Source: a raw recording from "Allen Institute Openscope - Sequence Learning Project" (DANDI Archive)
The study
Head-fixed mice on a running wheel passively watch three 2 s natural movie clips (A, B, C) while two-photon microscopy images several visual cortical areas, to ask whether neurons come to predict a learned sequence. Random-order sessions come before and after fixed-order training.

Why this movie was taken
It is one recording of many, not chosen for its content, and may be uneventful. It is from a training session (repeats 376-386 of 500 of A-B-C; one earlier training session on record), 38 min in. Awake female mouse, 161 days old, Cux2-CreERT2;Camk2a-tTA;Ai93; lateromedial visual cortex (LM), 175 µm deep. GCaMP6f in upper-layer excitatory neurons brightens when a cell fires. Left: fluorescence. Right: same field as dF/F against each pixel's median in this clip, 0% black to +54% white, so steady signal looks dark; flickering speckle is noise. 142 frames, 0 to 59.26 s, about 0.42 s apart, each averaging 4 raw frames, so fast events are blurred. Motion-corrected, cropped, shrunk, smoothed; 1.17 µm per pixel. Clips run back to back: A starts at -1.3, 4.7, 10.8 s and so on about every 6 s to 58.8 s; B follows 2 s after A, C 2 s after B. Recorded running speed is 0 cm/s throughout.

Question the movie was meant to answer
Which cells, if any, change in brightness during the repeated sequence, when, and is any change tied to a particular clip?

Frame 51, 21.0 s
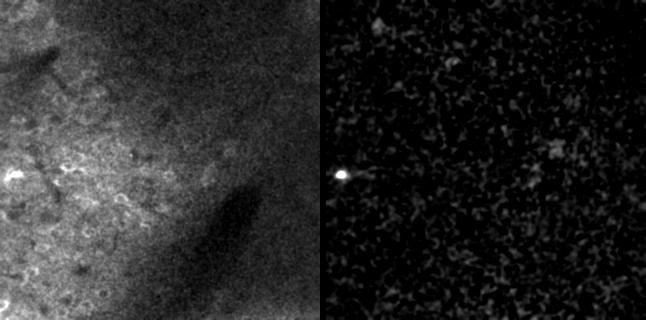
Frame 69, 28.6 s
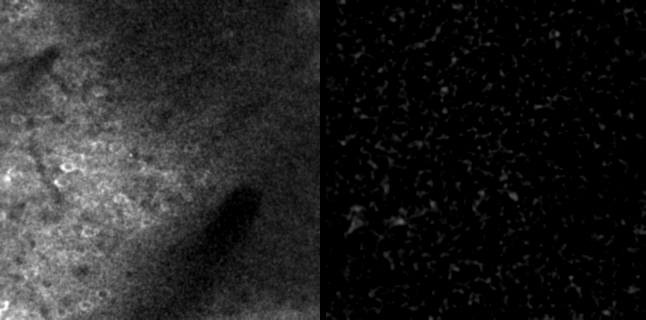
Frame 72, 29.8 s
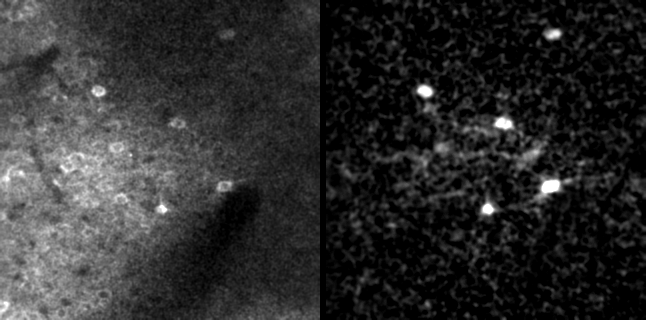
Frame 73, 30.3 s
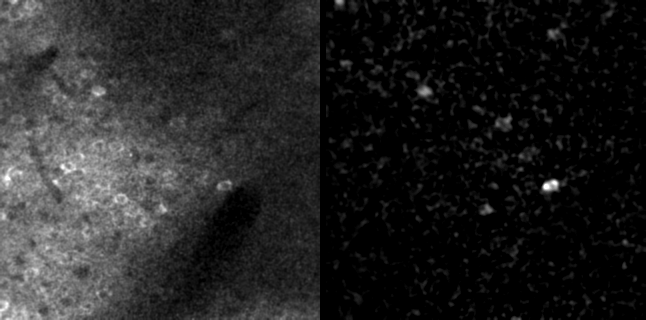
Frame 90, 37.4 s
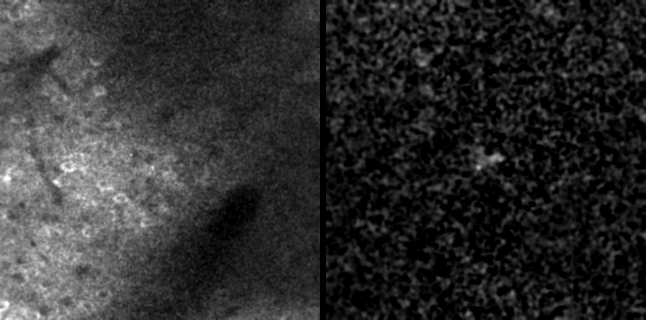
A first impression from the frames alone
A different neuron flares at C onset on two of the three passes where the shaded pair fails. Frames: the edge neuron flares about 0.2 s into C at 21.0 and 45.0 s, at the same site. It stays lit for about 0.9 s the first time and is still lit at 45.4 s the second. On both passes the shaded pair is almost or fully silent. On the five strong pair passes this neuron shows no comparable flare; the edge signal at 2.9 s was an adjacent cell. Inference: the same C onset may reach alternative small groups, through competition via inhibition or a different gaze position. If two firings fell randomly on ten passes, both landing on the three pair misses would happen about 7% of the time. The cell also fires in A (18.5 s, weakly 47.9 s), so this is only a lead.

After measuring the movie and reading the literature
Edge cell's alternation with C pair: probably chance
One brain cell flashed at the start of clip C on two of the three passes when two reliable clip-C cells stayed nearly silent, but three of its five flashes fell in other clips, and some cell in the field would match this well by chance in roughly 20-30% of cases.

What could not be tested comes first. The proposed alternation needs many passes on which the clip-C pair fails, plus gaze and pupil. Only 10 of 500 repeats are here, with three failures. In two later movies of the same cells both members never failed together (0 of 19 C onsets), so those movies cannot test it.

What is seen: a small soma at the left edge brightens by 40-42% at 21.0 and 45.0 s, about 15 times its noise, on 2 of the 3 passes when the pair is nearly silent and on none of the other seven. The adjacent cell responsible for the 2.9 s signal is separate and flat during both flares. Motion is at most 0.3 px. Frame averaging blurs onset times and contrast clipping lowers peaks, but neither moves a flare to another pass.

The reading that C onset recruits this cell as an alternative is not supported. Three of its five events fall outside C (A, A, B), in two bouts crossing clip boundaries; two of five in the onset window needs no tuning (P=0.31). The reader's 7% holds for one pre-chosen cell. Searching 96 regions, at least one would match in 19-31% of simulations, whichever of two nulls and four thresholds is used. That allows chance; it does not prove it.

Evidence the other way: within this clip the edge cell and pair are negatively related (rho -0.70, p 0.025; permutation p 0.01), and no other region shows the same pattern at C onset.

In the later movies, 3 and 6 days on, the cells were matched by local pattern. The pair's tie to C persists: p1 and p2 fire on 9 of 9 C onsets in a fixed-order session, and on 6 and 9 of 10 in a random-order period. The edge cell fires on 0 of 19, including 5 windows where one pair cell failed. This shows no lasting C preference, but says little about the first session.

Why the pair fails is untested. A shared state is plausible, since three C-responsive somata covary (r 0.72-0.92). Field-wide C firing also follows the pair, but only because the last three passes are low (first seven: p over 0.36), and two of three other repeat C-firing regions each fire on a miss pass. Preceding B activity is another post-hoc possibility. No inhibition was measured.

That different sparse cells answer different repeats of one natural image is already known in mouse V1 (PMC7018721), as is variable gain to repeated movies (PMC8397750). No paper on these recordings was found. I commit to chance overlap, at about 70%.

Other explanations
1) Shared state or gaze (about 22%). For: p1, p2 and a third C-responsive soma covary (r 0.72-0.92); the number of other ROIs firing at C onset follows the pair over 10 passes (rho 0.57-0.77, p 0.009-0.086). Against: this rests on the last three passes, with no relation in the first seven (rho 0.31-0.41, p over 0.36), so it may be slow decline; the continuous population measure was not significant (rho 0.58, p 0.077); in the full 2 s C clip the 20.8 s pass is not low (4 ROIs vs 5-7 before); of the three other ROIs firing on two or more C passes, two each fire on a miss pass. Untested: pupil, gaze. Running was 0.
2) After-effect of a strong preceding B response on the pair (part of 1; noticed post hoc): 12 and 13 ROIs fire in B before the 20.8 and 50.8 s misses, 3 before the 44.8 s miss; B count vs pair rho -0.66, p 0.037; vs edge rho 0.26, p 0.47. Does not explain the edge flare.
3) Competition through inhibition (about 4%). For: the negative relation in this clip. Against: the third miss (50.8 s) has no C-onset edge flare; in rec_16015146 one of the pair fails in 5 of 10 C windows and the edge cell fires in 0 of 10. No inhibition was measured.
4) Motion, focus or neighbour bleed (about 2%; on both C flares the neighbour is flat): checks. (Remaining about 2%: other.)

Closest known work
Nearest: PMC7018721 (opened, passages only). Mouse V1 two-photon; a natural image is represented by sparse neurons whose active pattern changes from trial to trial. Same: different cells on different repeats. Differs: static images, V1, overlapping receptive fields, no competition claim.
PMC8397750 (opened, passages only): repeated natural movie in mouse V1; episodes precise in time, variable in gain over trials and weeks. Same as the C pair. Differs: no replacement of one cell by another.
PMC8748999 (opened, passages only): On-Off cortical state drives shared variability in monkey V4. Differs: species, area, about 100 ms timescale.
PMC10849505 (opened, passages only): mouse V1 sequence learning, sparser responses after training; no pass-by-pass alternation in the passages read.
PMC10192216 (abstract only): another OpenScope dataset.
Left as new: only that in LM one cell fired on 2 of 3 pair failures, which is not established beyond chance.

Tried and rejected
Motion and focus: negative. Neighbour bleed: flat at both C flares. My own earlier reading that misses are a field-wide weak C response: weakened, because it depends on the last three passes and two of three other repeat C-firing ROIs fire on a miss pass. My reading that later sessions are a strong test of alternation: withdrawn, since both pair cells never failed there. First re-identification run stopped at the image border and was fixed. A wider search round the edge cell found one event at its site in rec_16015146 (43.3 s, B+0.4 s) and a nearby one, possibly another structure, at 34.0 s in B in rec_16015162. ROIs were detected by activity in this clip and include duplicates of p1, so ROI counts are not exact cell counts.

